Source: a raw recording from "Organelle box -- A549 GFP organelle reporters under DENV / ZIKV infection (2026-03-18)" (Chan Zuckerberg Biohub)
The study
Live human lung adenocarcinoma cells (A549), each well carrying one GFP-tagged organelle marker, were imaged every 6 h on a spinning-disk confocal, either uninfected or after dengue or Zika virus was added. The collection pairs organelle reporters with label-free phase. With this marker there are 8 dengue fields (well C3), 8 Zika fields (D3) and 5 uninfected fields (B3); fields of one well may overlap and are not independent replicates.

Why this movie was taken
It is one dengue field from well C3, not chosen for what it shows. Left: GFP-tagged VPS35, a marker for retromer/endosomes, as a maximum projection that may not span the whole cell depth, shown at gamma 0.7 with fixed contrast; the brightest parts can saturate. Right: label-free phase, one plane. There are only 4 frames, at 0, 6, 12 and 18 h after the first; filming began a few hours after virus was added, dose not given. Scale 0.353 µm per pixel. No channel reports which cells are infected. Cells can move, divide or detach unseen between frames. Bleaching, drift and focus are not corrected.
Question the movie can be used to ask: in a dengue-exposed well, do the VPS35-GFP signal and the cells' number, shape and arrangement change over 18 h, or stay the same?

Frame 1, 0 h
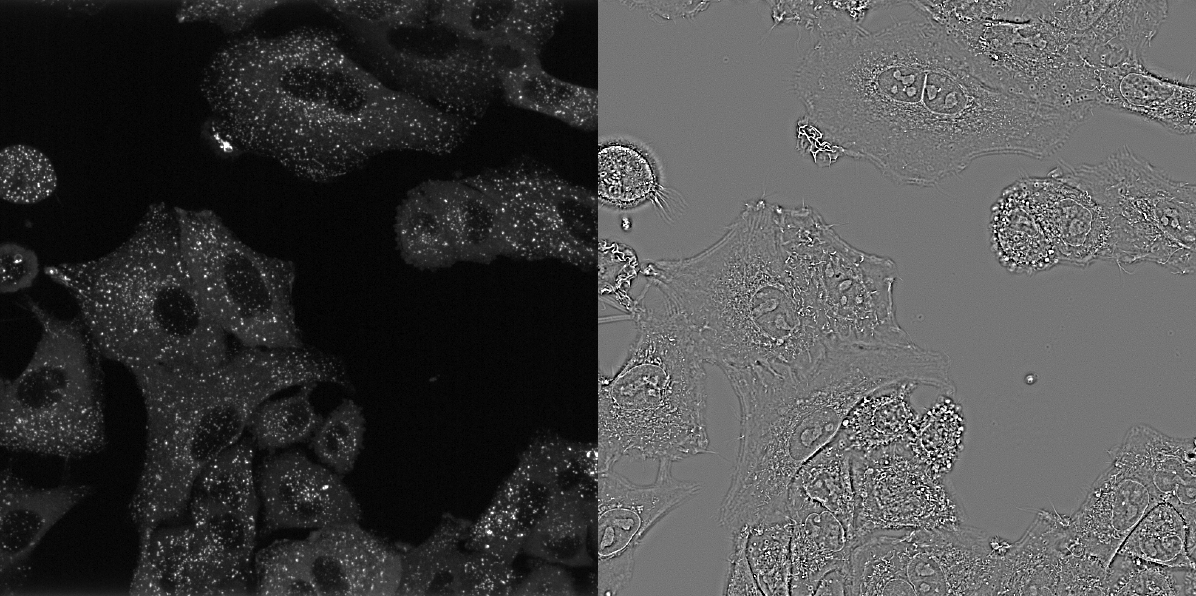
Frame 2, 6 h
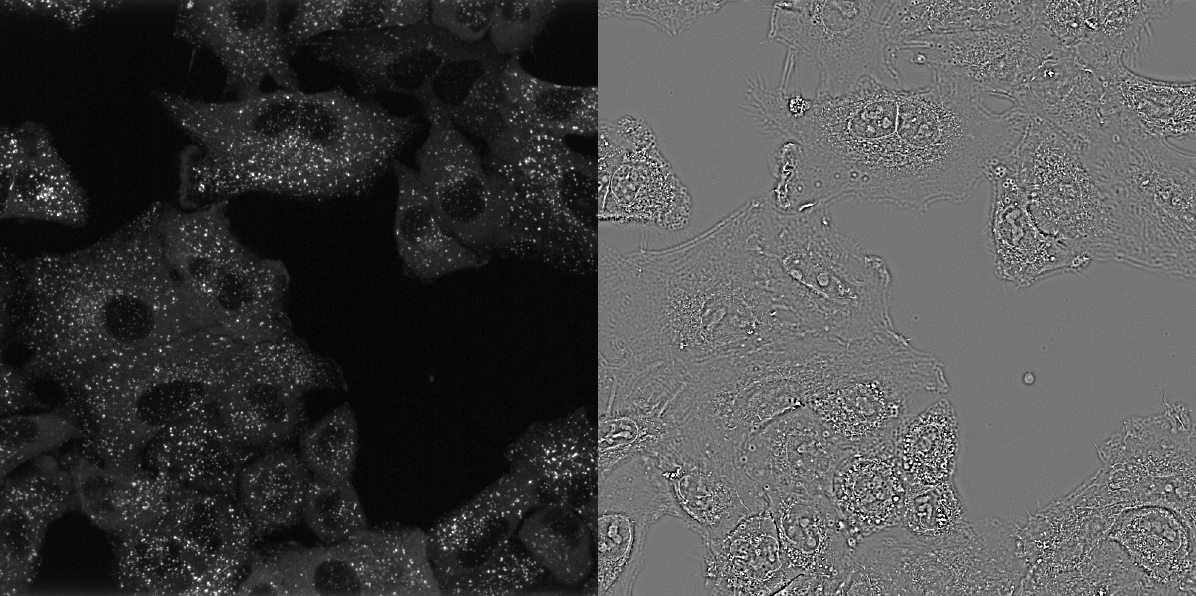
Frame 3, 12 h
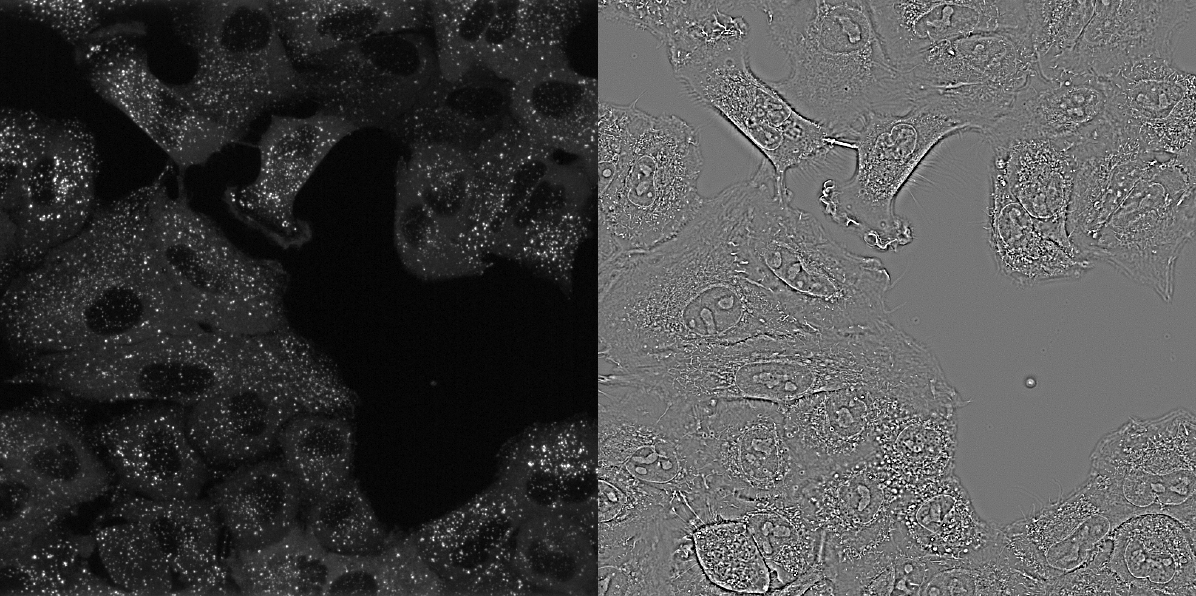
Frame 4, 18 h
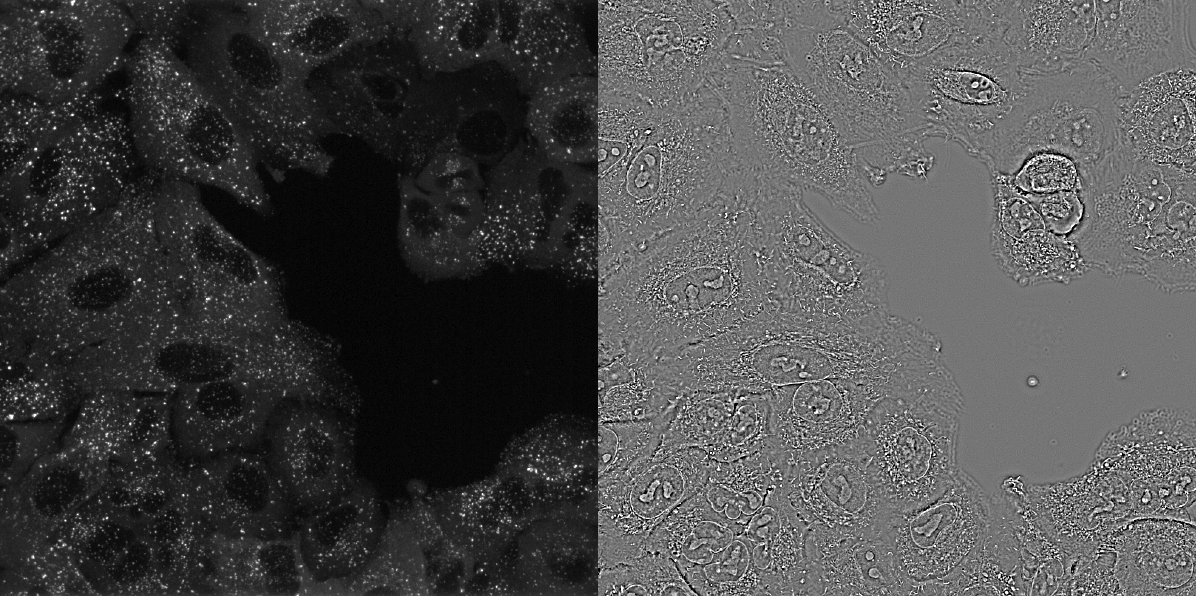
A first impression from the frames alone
A paired-nucleus cell may have been pulled into two cells. At 0 and 6 h two nuclei press together, with a straight line between them in phase but no obvious VPS35 gap across the shared cytoplasm. At 12 h two bright narrow cells flank that place, joined by a fine strand, and the right one carries a ruffle like the one at the paired-nucleus cell's lower end at 6 h. By 18 h the bright narrow cell has one large round nucleus, which fits poorly with it having stayed binucleate. Separation by opposed crawling (cytofission), late abscission, or two overlapping cells parting would fit. Against this, the left cell seemed to have two nuclear profiles at 12 h, and identity is not secure across 6 h gaps.

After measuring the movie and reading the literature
Two-nucleus cell gives way to two cells
In one place in one movie, a large lung cell with two nuclei pressed together is replaced within six hours by two smaller joined cells that together hold most of its fluorescence, more likely through ordinary cell division than by being pulled in half, although the moment itself was not filmed.

Two tests this story needs are missing or failed. Whether a membrane already lay between the nuclei could not be settled: my measurement also missed a contact I can see between neighbouring cells. And mitosis could not be tested, since there is no frame between 6 and 12 h and no chromosome marker here.

What is seen is one event. At 0 and 6 h a large flat cell shape holds two nuclei pressed together, a straight line between them. At 12 h two narrow, steep-edged cells lie there, joined by a strand, each with a ruffle facing outward. The first reader's description holds.

Do the two cells account for the one? Their GFP sums, 896 and 811, make 92% of the 6 h value of 1857. The same outlines placed at random on cells never reached this total in 20,000 resampled pairs. Yet two unrelated outlined regions sum to 84%, so this supports descent without proving it. Puncta match from 6 to 12 h (168, 169) but fell from 221 over the previous interval. At 18 h one bright cell remains with a sum of 1182, too much for either cell and too little for both; its partner was not found.

Division is the explanation I favour, at about 55%. Six hours is enough, both cells look like respreading sisters, and DENV_6 shows a telophase whose GFP sum ran 553, 426, 598. Against it, nothing at 6 h suggests mitotic entry and only the left nucleus is measurably lobed. Pressed sisters parting (18%), splitting without mitosis (14%) and mistaken identity (13%) remain open. Pressed sisters gained ground, because DENV_6 daughters came to look like one cell with paired nuclei.

It does not repeat. In five other movies, 0 of 4 comparable paired-nucleus cells noted by eye separated; most stayed paired, and one came to show about four nuclear profiles. So this describes one cell and not a habit of binucleate cells, and nothing ties it to dengue.

The maximum projection could hide a thin membrane or stack two overlapping cells into one outline, and the single phase plane could miss a boundary at another depth. Neither could create the two 12 h cells. Gamma, saturation (103 to 140 pixels per frame) and hand outlines limit the sums.

The nearest opened paper filmed binucleate fibroblasts dividing into two mononucleate cells (PMC6702736); the same process is reported in bronchial epithelium (PMC5355243). Little is left as new. The archive's 3D channels at 0 and 6 h would test the membrane; imaging every 5 to 10 minutes would test the division.

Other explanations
1. Two sisters already separated by membrane, pressed together, then parting: about 18%. For: the membrane test could not rule it out, and DENV_6 daughters become one outline with paired nuclei and a line (1 case). Against: no contact line is seen by eye across the cytoplasm.
2. Cytofission or late bridge breakage without mitosis: about 14%. For: paired nuclei, strand, outward crawling; 6 h is long enough. Against: no constriction at 0 or 6 h; the nuclear outlines changed from smooth pressed ovals to a lobed look.
3. Mistaken identity, with one cell arriving from elsewhere or the left keeping both nuclei: about 13%. For: 6 h gaps, two or three lobes in the left nucleus, unrelated regions also summing to 84%, unresolved 18 h fate. Against: the strand, the ruffle, the GFP null.
4. Dengue effect: cannot be tested; no infection marker.
5. Imaging artefact making two cells out of one: very unlikely, as both channels show them.

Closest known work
Nearest: PMC6702736 (opened at search-word passages). Live imaging of binucleate BJ-LT fibroblasts that entered mitosis, aligned all chromosomes and divided into two mononucleate 4N cells; it also reports cytofission of bridge-linked cells after 5 to 6 h of adhesion. Same: two-nucleus cell to two cells, and both main rivals. Differs: fibroblasts, induced binucleation, the division actually filmed. Left as new: only that one such sequence may occur in A549 in a dengue-exposed well.
PMC5355243 (opened at passages): bipolar and multipolar mitoses of binucleate bronchial epithelial and mesothelial cells; mean bridge stage about 111 min in untreated HBEC that complete abscission. Same process in airway cells; the cause there is asbestos.
PMC4891019 (opened at passages): daughters refuse into binucleate cells, and a binucleate cell enters multipolar mitosis; reverse or multipolar case.
PMC11287020 and PMC3208627 (abstracts only): tetraploid cells divide with clustered centrosomes or multipolarly.

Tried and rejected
Line-extension test for a membrane: the known contact was not detected in phase and its GFP dip matched the test value at 0 h, so the test is uninformative. Automatic nuclear outlines from GFP holes merged paired nuclei and leaked at 12 h; replaced by hand tracing. Tracking the second cell to 18 h: no matching nucleus, and a top-left cell cannot be told from one already at that edge. Nuclear area as a ploidy test: too weak. The earlier report said one shared cytoplasm was probable and that sister-like pairs occur in four movies; the first is withdrawn, the second narrowed to the pairs in ZIKV_8 and DENV_6. Searches for A549 binucleate fate, retromer in infected A549, and dengue with cytokinesis gave nothing closer.

